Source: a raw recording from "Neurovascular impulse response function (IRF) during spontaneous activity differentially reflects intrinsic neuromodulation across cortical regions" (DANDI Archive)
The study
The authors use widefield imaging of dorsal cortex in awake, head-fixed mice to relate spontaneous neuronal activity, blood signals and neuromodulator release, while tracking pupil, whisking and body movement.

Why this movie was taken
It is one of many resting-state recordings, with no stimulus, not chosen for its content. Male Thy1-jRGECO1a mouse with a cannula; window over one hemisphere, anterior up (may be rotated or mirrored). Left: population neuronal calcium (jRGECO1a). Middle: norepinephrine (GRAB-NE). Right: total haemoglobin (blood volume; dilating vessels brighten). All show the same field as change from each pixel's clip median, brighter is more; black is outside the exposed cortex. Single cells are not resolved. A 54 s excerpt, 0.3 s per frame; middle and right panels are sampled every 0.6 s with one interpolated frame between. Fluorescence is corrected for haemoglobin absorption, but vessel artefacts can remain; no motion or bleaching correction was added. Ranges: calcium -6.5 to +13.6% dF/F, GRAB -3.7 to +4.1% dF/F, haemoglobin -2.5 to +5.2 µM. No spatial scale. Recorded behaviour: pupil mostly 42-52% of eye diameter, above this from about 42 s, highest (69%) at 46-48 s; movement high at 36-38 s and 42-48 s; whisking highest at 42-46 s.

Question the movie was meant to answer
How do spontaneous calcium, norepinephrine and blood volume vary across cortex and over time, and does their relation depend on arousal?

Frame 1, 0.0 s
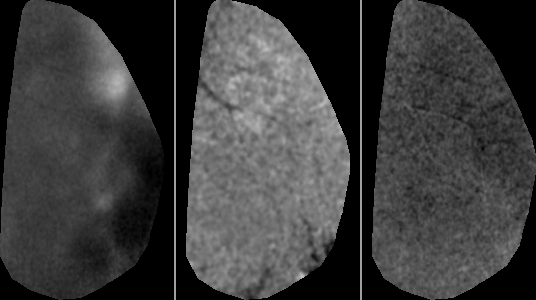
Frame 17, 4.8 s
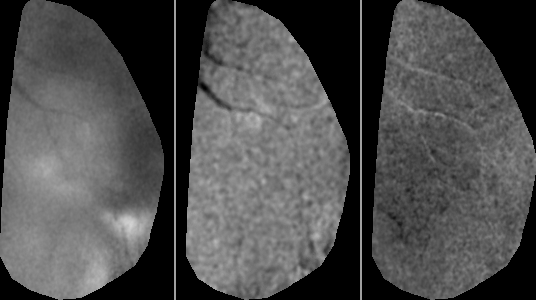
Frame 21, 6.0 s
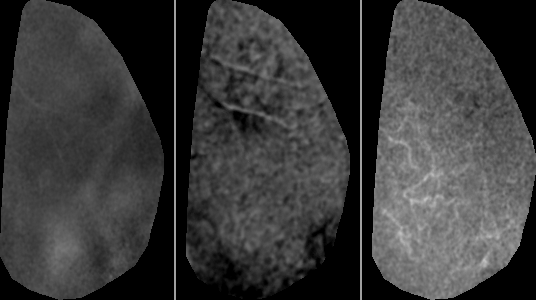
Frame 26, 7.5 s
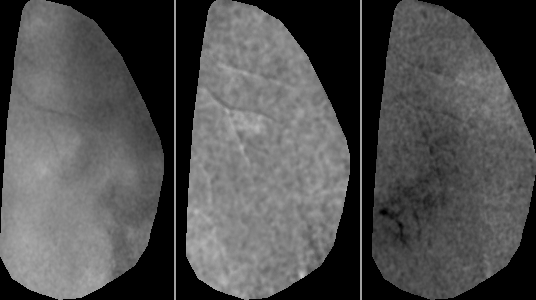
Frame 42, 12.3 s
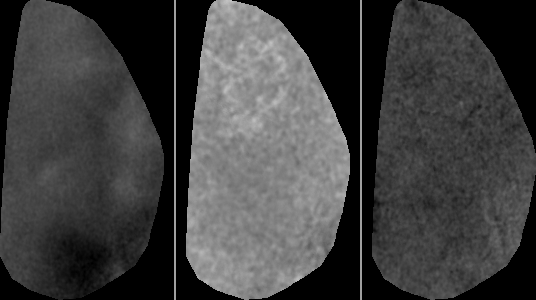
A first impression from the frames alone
A lateral territory appears to fire in lulls and stay low during broad surges. Seen: during broad activity a compact wedge stays lower than all its neighbours (1.5, 4.5, 10.8, 13.8, 29.1, 35.4, 41.4 s, and between the two foci at 43.2-46.2 s). In lulls, a focus at or overlapping that place is among the few active populations (0.0, 15.3, 18.3, 20.1, 33.9, 36.9, 39.9 s). It is strongest at 33.9 and 39.9 s, and about 1.5 s later, at 35.4 and 41.4 s, the place is low while its surroundings are active. A lower response gain could explain weak surges but not selective firing in lulls. Inference: this population may be driven in opposition to the rest of cortex, for example by surround inhibition or a separate thalamic input. The notes describe the foci singly and do not link them to the low wedge.

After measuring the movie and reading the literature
Side patch mostly follows the brain-wide rhythm
A patch at the side of one mouse's cortex that seemed to fire when the rest was quiet in fact rose with 14 of 15 brain-wide peaks and fell with 14 of 15 troughs; it only looked dark beside stronger neighbours, with a few bursts of its own.

Tests that could not be run come first: there is no atlas or sensory map, the full recordings were not available, and widefield imaging cannot show single-cell antiphase. One of the reader's stated refutations, a correlation positive at all lags in other runs, is not met: at lags of 2-3 s it dips to -0.27 and -0.11 in the other same-mouse movies.

The cortex of this awake mouse brightens and dims largely as a whole, with local foci riding on top. The first reader saw a lateral patch that stays dark in surges and lights up in lulls, and proposed that it is driven against the rest.

The dark wedge is seen: it sits at one place in 7 of 10 named surge frames. Bright spots occur at all 7 named lulls, but 5 of 7 peak 8-19 px medial of the wedge, and outlines overlap only partly. 

The opposition is not supported. The wedge rose into 14 of 15 hemisphere-wide peaks and fell into 14 of 15 troughs; zero-lag r is 0.88, interval 0.83-0.92, and 0.87 without its neighbourhood. It rose before 9 of 10 named surges, two only slightly. In 4 of 6 testable lulls wedge and focus were dimming with everything else; both truly burst once, at 33.9 s, and the focus alone at 39.9 s. The stills hid this. The wedge looks dark because its gain, 1.07, lies beside a focus with gain 1.80. Lower gain plus independent local activity reproduces its shares of bright lull and dark surge frames.

Evidence against this reading: opposed steps were 15 of 123, above the tile median of 4; the medial focus slightly exceeds the null, as do 8 of 124 tiles, about chance; under blockade the null fits poorly, 36 of 129 tiles exceeding it. In the first 42 s the wedge's contrast recovers about 0.9 s after peaks, a possible delay that neither the full clip nor the other same-mouse movies confirm.

In two further movies of this mouse, registered by vessels, the patch also moves mainly with the mean (17/26 and 16/22 peaks), without the surge-low effect. In the two other mice only whole maps were examined; no pixel is negatively correlated at zero lag. Vessel artefact is unlikely.

Clip-median subtraction and selected stills could create the impression of opposition. Cause, area and circuit are untested. The nearest paper opened, PMC10991327, already explains apparent negative relations by waves within shared activity; PMC6510533 describes area-dependent shared fluctuations with additive local responses. The record does not mention the patch; the paper was not found.

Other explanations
1. Late recruitment: wedge DoG-g correlation in 0-42 s is -0.26 at lag 0 and +0.53 at +0.9 s (circular-shift p <0.01, chosen after seeing it); peak-triggered DoG goes from -1.05 to +0.35 at +0.9 s over 14 peaks. Raw lag only 0.07 s. Absent over the whole clip (-0.02 at +0.9 s), not significant in the second rest movie (+0.17, p 0.13), absent under blockade. About 30% as a contributor, 8% as main cause.
2. True opposition or surround inhibition: contradicted by peaks, troughs and positive r. For it: 15 of 123 opposed steps, residual r -0.42 with central cortex (partly forced by removing a shared mean), and a real burst in a lull at 33.9 s. About 4%; occasional opposing episodes cannot be excluded. Inhibition and thalamic input cannot be tested here.
3. Adjacent areas (for example auditory/temporal beside barrel/parietal): fits the scattered peaks and partial overlap; likely part of the picture; needs an atlas or sensory map, not available.
4. Vessel or haemoglobin artefact: wedge residual r 0.08 with local NE and 0.04 with haemoglobin, at most 0.11 with lag. About 3%.
5. Display, median subtraction and excerpting: the clip median sets what counts as dark, reader-chosen stills hide that most 'lull' foci were falling, and local contrast subtracts high-gain neighbours. These could produce the impression of opposition; they cannot produce the shared rise and fall. Saturation 0.2%.

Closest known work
Nearest: PMC10991327 (opened, passages): widefield calcium in mice, awake and anaesthetised; standing and travelling waves, with negative functional connections explained by propagation. Same: apparent opposition arising within shared activity. Different: large-scale components, no single lateral patch.
PMC5648115 (opened, passages): awake GCaMP mice; every pixel's delay to the global signal, seeds including auditory and parietal, networks after global regression. Same measurement, different question.
PMC6510533 (opened, passages): large ongoing fluctuations, strength differing by area, adding to local responses. Same: shared plus additive local activity. Different: bilateral, task.
PMC5883328 (opened, passages): voltage imaging; arousal affects visual, auditory and barrel cortex differently. Triggered on arousal, not on the global signal.
Left as new: only the description of this patch in one mouse.

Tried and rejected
Opposition tested by zero-lag and lagged correlation, exclusion of the neighbourhood, ring comparison, multilag regression, peak and trough counts, and opposed steps. Correction to my first version: correlation is not positive at every lag. In the whole main clip it is (0.13 to 0.88), but in 0-42 s it is -0.03 to -0.09 at several lags of 1.2 s or more; in the second rest movie down to -0.27, and under blockade -0.11, at +2.4 to +3 s. These are long lags, beyond the shared fluctuation's own memory, which I did not test for significance; so the reader's refuting condition 'positive at all lags in other runs' is NOT met. The rejection rests on the zero-lag and event counts. The methods do detect weaker coupling (anterolateral patch r 0.51; blockade minimum 0.40), but no truly opposed region existed as a positive control. Negative DoG-g correlation is not special: 24-28% of positions are more negative. Registration by vessels r 0.79 and 0.65. Not run: all runs and mice at a registered disc, atlas or sensory map, two-photon.

